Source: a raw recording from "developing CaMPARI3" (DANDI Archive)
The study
CaMPARI is a fluorescent calcium sensor that violet light converts permanently from green to red while calcium is high. Its fluorescence also dims reversibly on binding calcium, so active cells get darker, opposite to GCaMP. The authors expressed CaMPARI1 and candidate variants in mice with viral vectors and compared them by two-photon imaging.

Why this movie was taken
It is one of many activity recordings made for that comparison. A P60 mouse (AAV CaMPARI 1 C8, sex unknown) expresses CaMPARI1 after local AAV injection; primary visual cortex is imaged at 950 nm after photoconversion. Whether stimuli were shown, depth and scale are not recorded. Left: fluorescence. Right: same area, each pixel's fall below its 85th percentile in this clip, in noise units, from 1 (black) to 15 (white); a calcium rise would light up. Faint flickering mottle is noise; movement, bleaching, stray light or vessel shadows can also show, and no motion or bleaching was corrected. The clip covers 0 to 39.73 s in 150 frames, each averaging 8 raw frames (30 Hz), smoothed over 0.40 s and in space, so fast events are blurred. The central 492x492 of 512x512 px is shown. The excerpt was placed using the authors' traces, so is not random; the picture may be rotated or mirrored.

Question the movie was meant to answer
Does CaMPARI1 fluorescence in this field change over time, and if so where, when and how locally?

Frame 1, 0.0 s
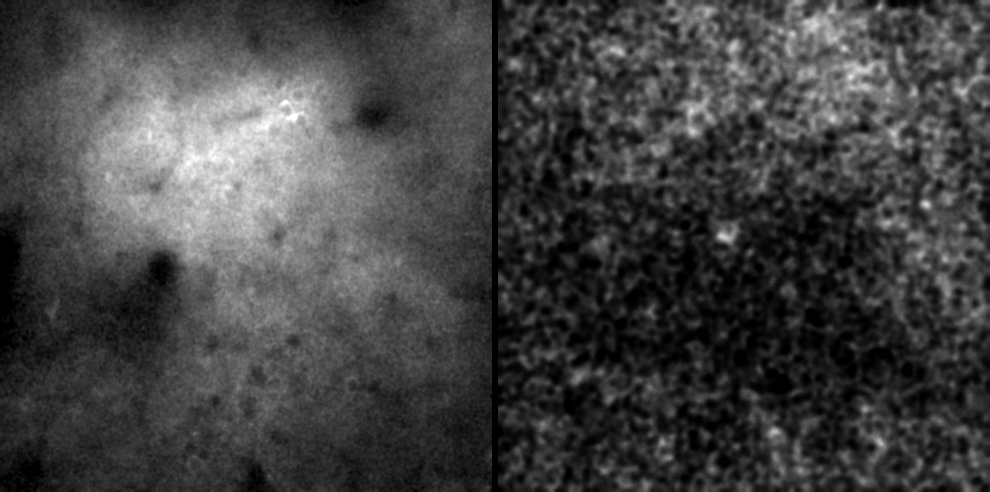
Neurons in this patch of mouse visual cortex make CaMPARI1 from a locally injected virus, so sensor fills cell bodies and the dense mesh of axons and dendrites (neuropil) between them. When a neuron fires, calcium enters through voltage-gated channels and binds the sensor's calmodulin, which dims it until calcium is cleared. Violet light has already converted some sensor permanently; this recording asks whether the reversible dimming still reports ongoing activity.

Expression is uneven: the neuropil glows most strongly in one broad patch, with a few bright small profiles within it, while small dark round gaps are probably nuclei or weakly expressing cell bodies. The larger dark areas are probably blood vessels or their shadows.

At this moment one compact spot near the middle of the field, about the size of those round gaps, sits well below its own bright level against quiet surroundings. It may be a neuron with raised calcium, and a smaller spot to one side is a weaker candidate. Tissue above and below the quiet zone is also mildly dimmed. Shared neuropil activity could do this, but so could a slow brightness drift or tissue movement. A single frame cannot separate these; recovery of the compact spot while its neighbours stay steady would favour calcium.

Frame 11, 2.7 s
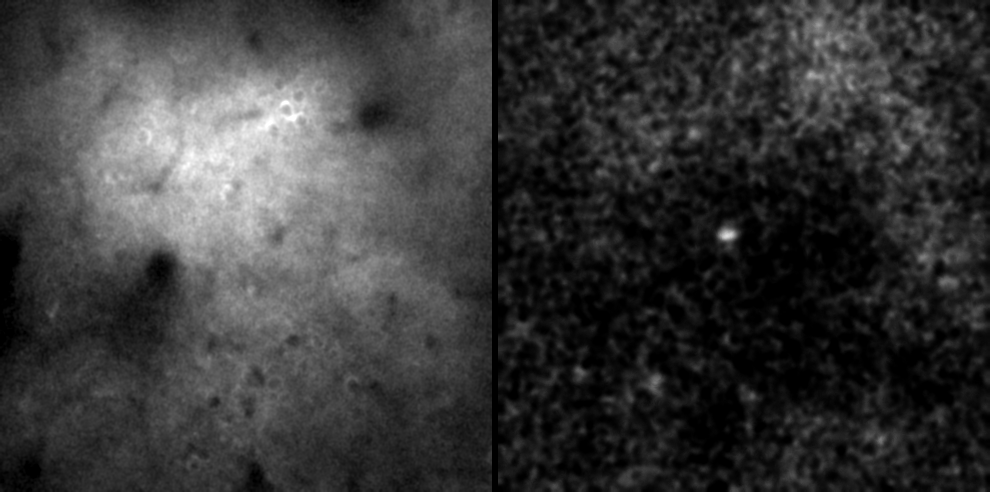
One small site near mid-field probably holds raised calcium while the tissue around it settles. Its sensor dims further from 0 s to about 2.1 to 2.4 s, reaching roughly 9% below the adjacent tissue, then begins to recover by 2.7 s. A slow build-up like this could come from repeated spikes adding calcium faster than pumps clear it. Field-wide drift cannot explain a site that deepens as its surroundings start to brighten, and the tissue moves by only a few percent of a cell width. No clear cell outline marks the site in the raw fluorescence, so it may be a cell body or a process.

A second compact site, in the dimmer tissue toward the lower left, is already dimmed at 0 s, is deepest near 1 s and regains only part of its brightness by 2.7 s, so its calcium probably falls slowly.

The broad dimming lifts, most clearly by 2.7 s. Declining neuropil activity could do this, but so could blood: in mouse visual cortex, calcium-insensitive GFP also dims when overlying vessels dilate (PMC12119086). Cell outlines look clearer than at 0 s mainly because the first images average fewer raw frames, so they do not show a change of focus.

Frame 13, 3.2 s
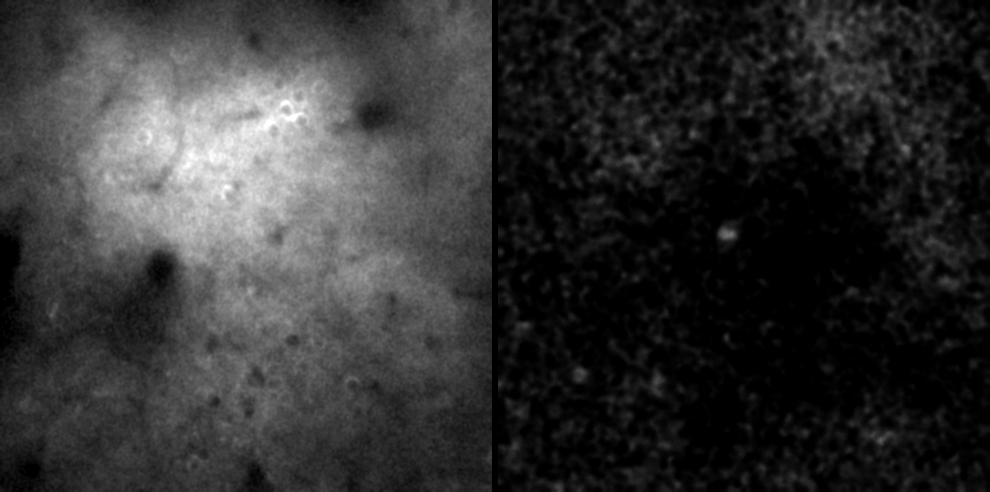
The mid-field site is probably beginning to clear its calcium. Its sensor regains about a third of its lost brightness between 2.7 and 3.2 s, step by step, without moving. Pumps and exchangers removing calcium, followed by its release from the sensor, could produce this return, after the slower build-up seen earlier. At 3.2 s the site is still about 7% dimmer than the tissue beside it, so recovery is far from complete.

Much of the return is shared: dimming lifts almost everywhere, most slowly toward the top and one side. Relative to adjacent tissue the site gains only about two percent, a small local recovery on top of the general brightening.

Such broad brightening could reflect quieter neuropil, or vessels nearer the cortical surface narrowing and absorbing less light. Cell and vessel outlines keep nearly the same contrast, so a focus change is not evident. The lower-left site brightens with its surroundings but stays about 5% below them, so its local calcium signal probably continues.

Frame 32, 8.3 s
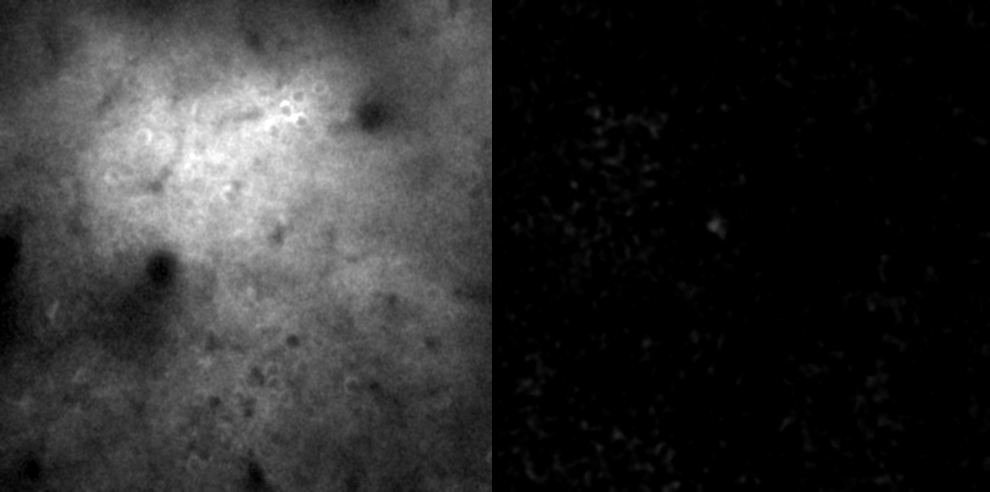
The mid-field site has probably finished clearing its calcium. Relative to adjacent tissue its sensor is still about 4% dim at 4.0 s and recovers fully by 5.6 s, so the dimming was reversible and roughly half of it took 1.6 s to disappear from its peak. The lower-left site also returns to its bright level by 4.8 s. Most surrounding tissue brightens mainly before about 4.5 s, so the slower tail of the mid-field recovery is local.

A second compact dimming then emerges beside the first, barely detectable at 7.5 s and clear at 8.3 s, about 6% below adjacent tissue. It is offset by roughly a cell-body width, so a neighbouring neuron, or another part of the same cell, may be taking up calcium while most tissue stays near its bright level.

The tissue barely moves and cell outlines hold steady over these seconds, which favours calcium over focus for the new site. Its small size and faint outline still leave its identity uncertain.

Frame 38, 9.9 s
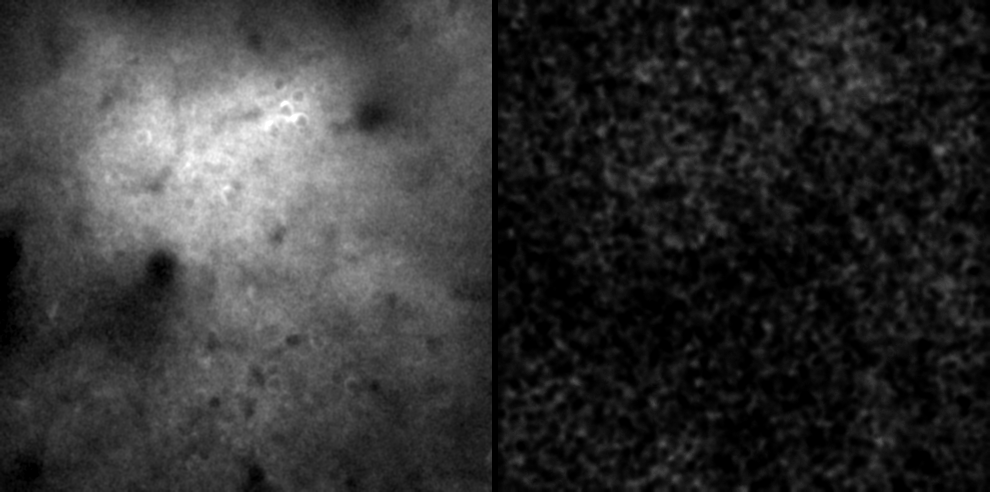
The second mid-field site is probably starting to clear its calcium as the tissue around it begins to dim. Its sensor brightens gradually from 8.3 s, and its difference from adjacent tissue shrinks from about 6% to 3 to 4% by 9.9 s. It therefore fades slowly, and some calcium may remain. Because it brightens while its surroundings darken, a shared drift cannot explain the recovery, which fits a local calcium rise.

A dimming already under way builds steadily across most of the field, taking overall fluorescence down by about 3% by 9.9 s. By then it is strongest in the upper tissue and toward the edges, weakest in a band through the middle and below. No new compact site stands out. Synchronous activity in the neuropil, where axons and dendrites of many neurons mix, could raise calcium this broadly.

Dilating vessels between this tissue and the objective could absorb light and darken it just as broadly. Focus is a weaker explanation, because cell outlines do not fade consistently and the field stays within a small fraction of a cell width.

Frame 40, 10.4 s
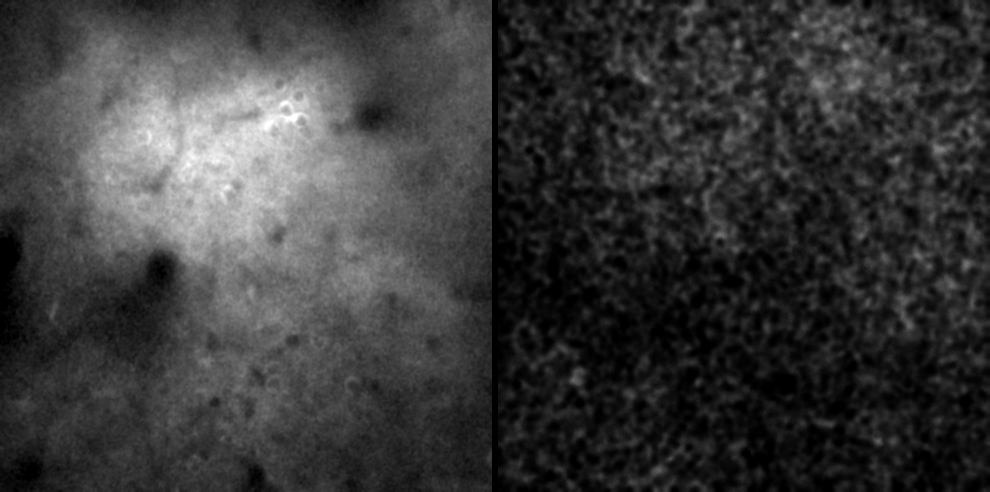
The lower-left site probably takes up calcium again as the neuropil continues to dim. Its sensor falls from about 1 to 2% below adjacent tissue at 9.9 s to 5% below by 10.4 s, in the same place as the compact dimming of the first seconds, while nearby tissue changes little. A repeated local fall at one position favours one cell or process firing again over a chance fluctuation.

The neuropil in the upper half and along one side extends its slow dimming, while tissue through the middle and below stays mostly near its bright level. If this is calcium, many axons and dendrites would be gradually becoming more active together in one part of the field. Blood-vessel dilation above that part could darken it in the same smooth way. The tissue shifts far too little here to darken the flank of the bright patch this much.

A small spot near one edge is clearest at 10.1 s and then blends into its dimming surroundings, so it is not convincing as a calcium event.

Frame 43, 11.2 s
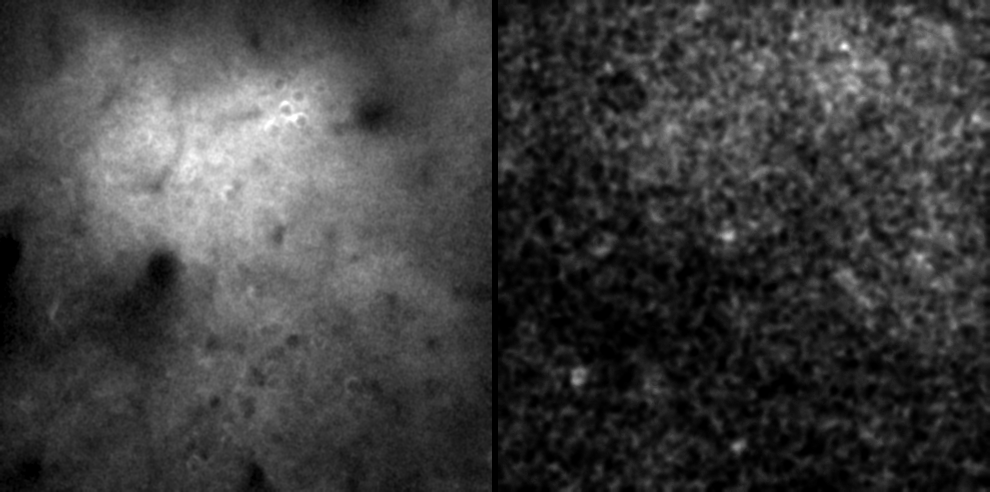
Two sites that dimmed in the first seconds probably take up calcium again while the wider tissue keeps dimming. The lower-left site strengthens to about 6% below its neighbours by 11.2 s; it coincides with a small bright crescent in the raw fluorescence, probably the cytoplasm on one side of a cell. The mid-field site, in the place where it dimmed near 2 s, falls from about 1% to 5 to 6% below adjacent tissue, clear by 10.9 s. A weaker spot appears low in the field from 10.9 s. Build-up over roughly half a second fits spikes adding calcium faster than it is cleared.

The return of both sites with a renewed broad dimming suggests that these cells follow a shared network state, or that something which darkens the whole tissue affects them more.

The neuropil dimming deepens through the upper half and one side, perhaps from shared activity or from vessels above absorbing more light. A thin arc and an oblique streak emerge by 10.7 s and persist, shapes that suggest edges of vessels or processes shifting slightly.

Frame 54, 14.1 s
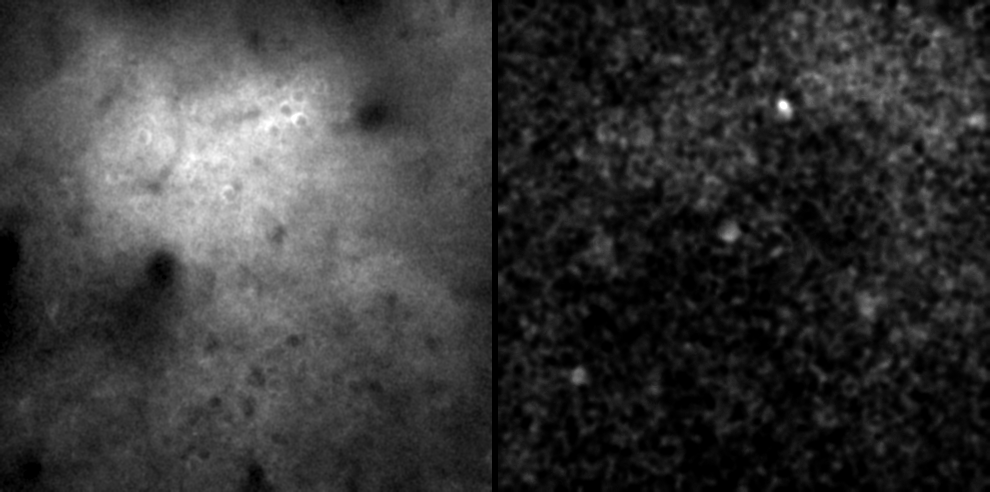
A ring-shaped neuron in the bright cluster probably takes up calcium throughout its cell body. Its sensor starts to dim by 12.3 s, falls furthest around 13.6 to 13.9 s to nearly 10% below adjacent tissue, and eases only slightly by 14.1 s, while the tissue around it brightens. The dimming covers the whole cell, about the width of its ring, whereas the rims of neighbouring neurons hold within about two percent. A focus change or movement should alter those neighbours too, so calcium in this one cell is the best explanation.

The mid-field site probably holds raised calcium for longer, deepest around 12.8 to 13.6 s and only slightly recovered by 14.1 s. The lower-left site stays dimmed at about 7% below its neighbours, and the low-field one disappears by about 13.1 s.

The broad dimming is deepest near 12.3 s, then lifts, lingering on one side. Quieter neuropil or narrowing vessels could explain this. The tissue is also most displaced near 12.3 s, but by only a few percent of a cell width; the oblique streak fades as it returns.

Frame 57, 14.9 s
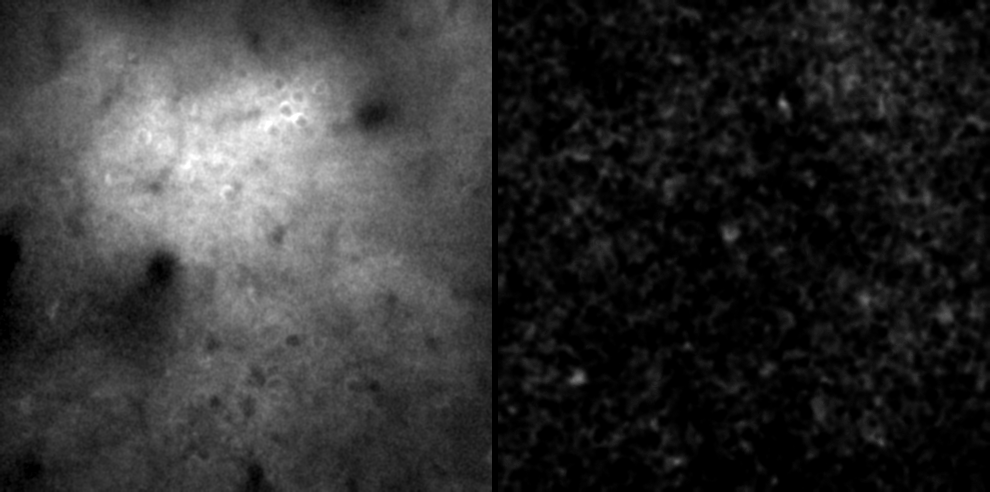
The dimmed neuron in the bright cluster is probably clearing its calcium. Its sensor brightens steadily from 14.1 to 14.9 s without the cell moving, and its deficit relative to adjacent tissue halves from about 9% to under 5%, so much of the loss is reversible within a second. What remains is a thin sliver along part of the ring. Neighbouring rings keep their brightness while this cell recovers, which favours calcium removal in one neuron over a returning focus.

The mid-field site regains brightness more slowly and is still about 5% below its neighbours. Part of both recoveries is shared: the broad dimming lifts over the same steps, lingering faintly toward the upper right, from quieter neuropil or less absorption by blood.

The lower-left site remains almost as dim as before relative to its brightening surroundings. Sustained firing could hold its calcium up for the roughly four and a half seconds since it reappeared; the tissue is too still for a displaced edge to be likely. Faint patches low in the field emerge by 14.7 s, too weak to call activity.

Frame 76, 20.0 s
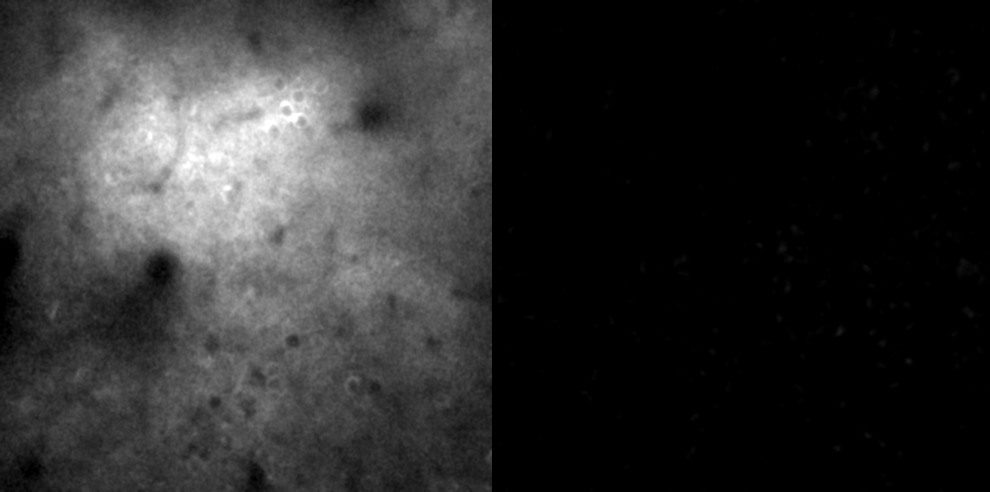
The lower-left site probably clears its calcium at last. Its sensor is brighter by 15.7 s and the site is no longer distinct by 16.5 s, so its dimming lasted about six seconds and was reversible. The sliver in the bright cluster is barely detectable by 16.5 s. The mid-field site fades from view by 15.7 s, but a slight local deficit of about two percent lingers to 17.6 s before it too is gone, so its calcium may fall more slowly than it first appears.

The whole field then brightens, mostly between 16.5 and 18.4 s, and stays bright to 20.0 s. Even the usual noise mottle almost vanishes, so most tissue now sits above its reference level rather than merely returning to it. Low calcium throughout the neuropil, as activity quiets, could do this. Narrowed vessels absorbing less light could do the same without any change in neurons. Cell and vessel outlines do not sharpen together, so a focus shift is less supported. With the tissue above its reference, small calcium rises would be hidden, so the absence of sites does not prove that neurons are silent.

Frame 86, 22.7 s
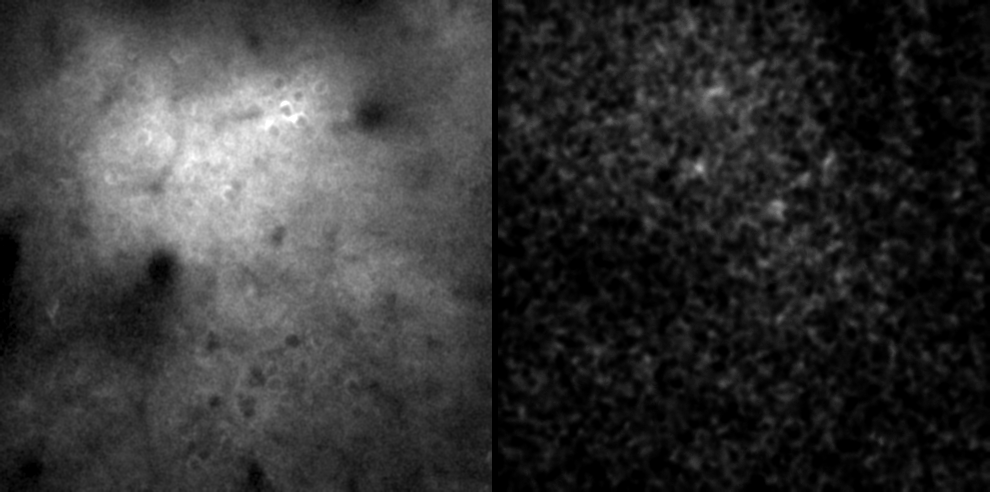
The neuropil probably leaves its quiet, bright state as a broad dimming returns. Little changes to 20.8 s. The sensor then starts to dim in the upper tissue and just beyond mid-field by 21.3 s, and by 22.7 s the dimming covers most of the field, strongest in and above the brightest patch and weakest toward the upper right. Shared activity in many axons and dendrites could raise calcium this gradually.

Blood is at least as plausible a cause. Vessels between the tissue and the objective could dilate over these seconds and absorb light, dimming cells and neuropil alike. The field hardly moves and outlines change contrast by only a few percent, so focus is not needed to explain it.

By 22.7 s a few compact spots stand out from this background, in and beside the brightest patch, already about 3% or more below their own neighbours. One sits where an oblique streak was visible at 21.9 to 22.1 s, so it may be a displaced process or vessel edge rather than a cell. They are candidate calcium rises only; persistence followed by local recovery would strengthen that reading.

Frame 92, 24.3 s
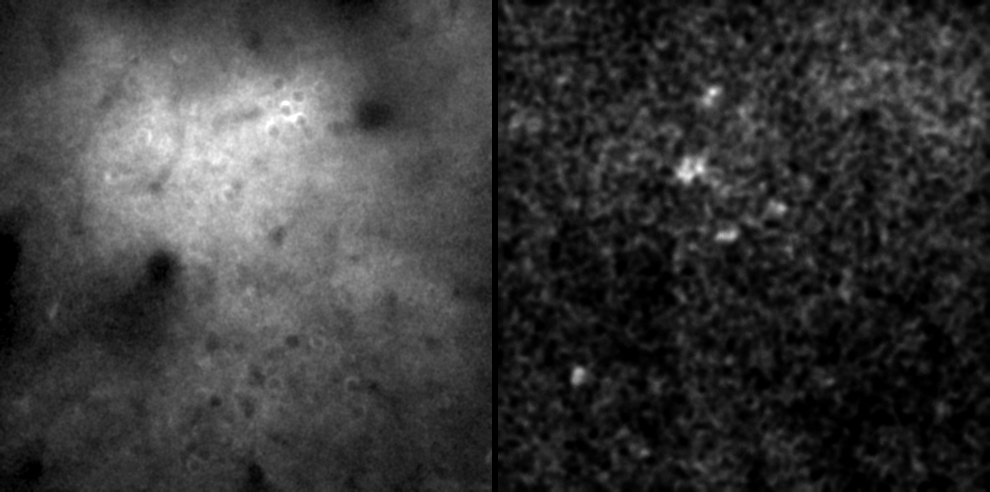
Several small sites probably take up calcium while activity in the surrounding neuropil shifts. Two in the brightest patch and one beside it were only candidates at 22.7 s, but they stay in place and dim further. The broader, two-lobed site in the patch keeps deepening to 24.3 s. The one beside the patch is strongest around 23.2 to 24.0 s and then eases, and the uppermost levels off at about 6% below its neighbours. The lower-left site appears again by 23.2 s and strengthens against quiet surroundings. These different time courses are hard to explain by one shared brightness drift and fit separate cells or processes.

The mid-field site also returns. From about 23.5 s it condenses at the end of a thin wavy line, in the place where it dimmed near 2 s and again near 13 s, so it is more likely a recurrently active cell or process than a chance edge.

The broad dimming eases below mid-field but grows toward the upper right, from shared activity or from overlying blood. Cell outlines show no common loss of contrast that would mark a change of focus.

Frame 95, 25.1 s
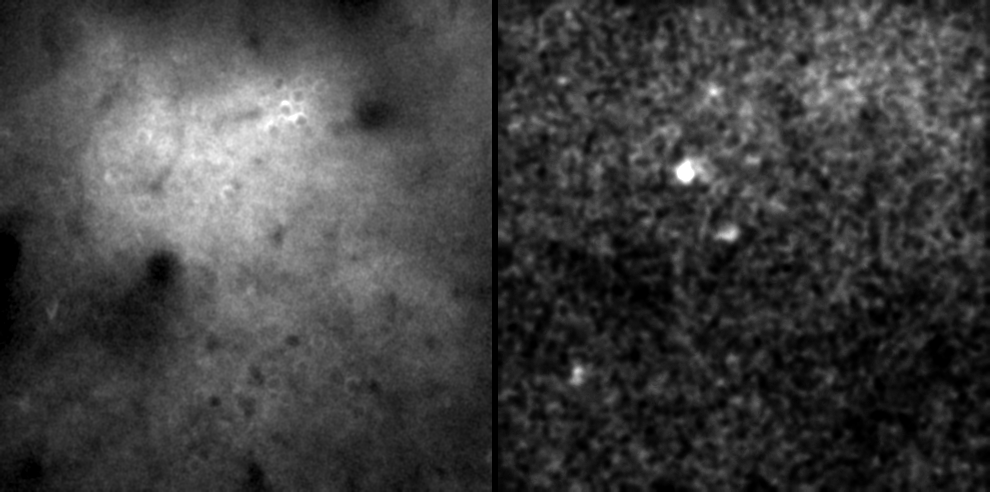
A neuron in the brightest patch probably keeps gaining calcium while its neighbours recover. The two-lobed site splits in behaviour: one lobe dims sharply to 24.8 s and becomes a compact, cell-body-sized spot at 25.1 s, about 12% below adjacent tissue, while the other weakens. Two adjacent cells, or a cell body and a nearby process, could follow such separate courses. The raw fluorescence holds a faint ring with brighter crescents in this place, and the dimming fills it, which points to a cell body.

The mid-field site dims a little further and holds its place. The site beside the patch almost disappears and the uppermost shrinks, although tissue around them dims; shared recovery cannot explain that. The lower-left site is deepest around 24.5 to 24.8 s, about 10% below its neighbours, and starts to ease by 25.1 s.

Broad dimming grows through the upper tissue, from shared neuropil activity or from dilating vessels absorbing light. Focus is unlikely to produce the strong spot, because the bright cluster of ring-shaped neurons stays as crisp as at any time so far.

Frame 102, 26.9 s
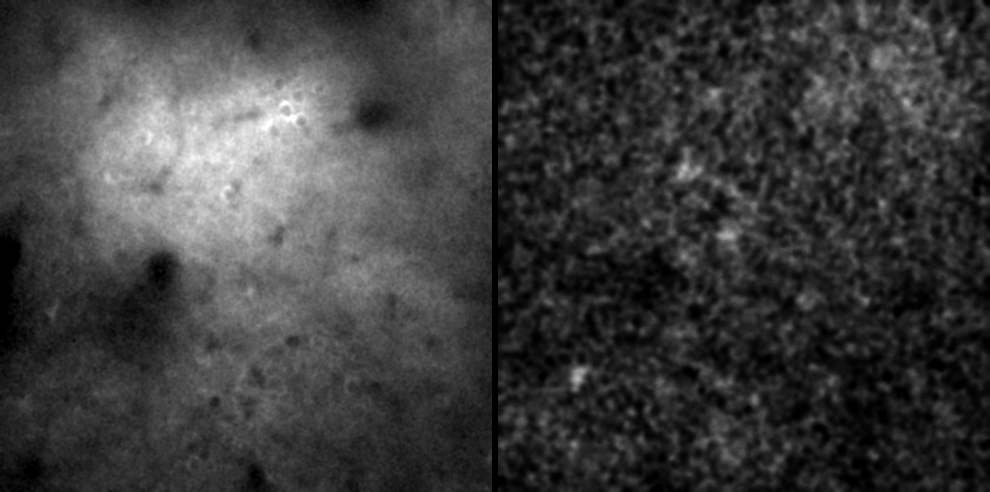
The strongly dimmed neuron in the brightest patch is probably clearing its calcium. Its sensor is lowest near 25.3 to 25.6 s, about 12% below adjacent tissue, then the spot shrinks and fades in place, leaving only a weak, irregular remnant by 26.9 s. The deficit halves in about one and a half seconds, largely before the neuropil around it brightens, so shared recovery cannot explain it. Such a decay fits pumps and exchangers removing calcium after repeated firing, with slow release of calcium from CaMPARI1 (PMC6202339) adding to the delay.

The mid-field site recovers more gradually and is still faintly dimmed, while the uppermost site holds to about 26.4 s before fading. The lower-left site weakens near 25.6 s, then dims again and persists to 26.9 s. These separate time courses favour local calcium signals.

Broad dimming stays near its deepest to about 26.4 s and only then eases, lingering toward the upper right. Neuropil activity or overlying blood could hold it there. The tissue moves by only about a hundredth of a cell width per image step, so movement adds little.

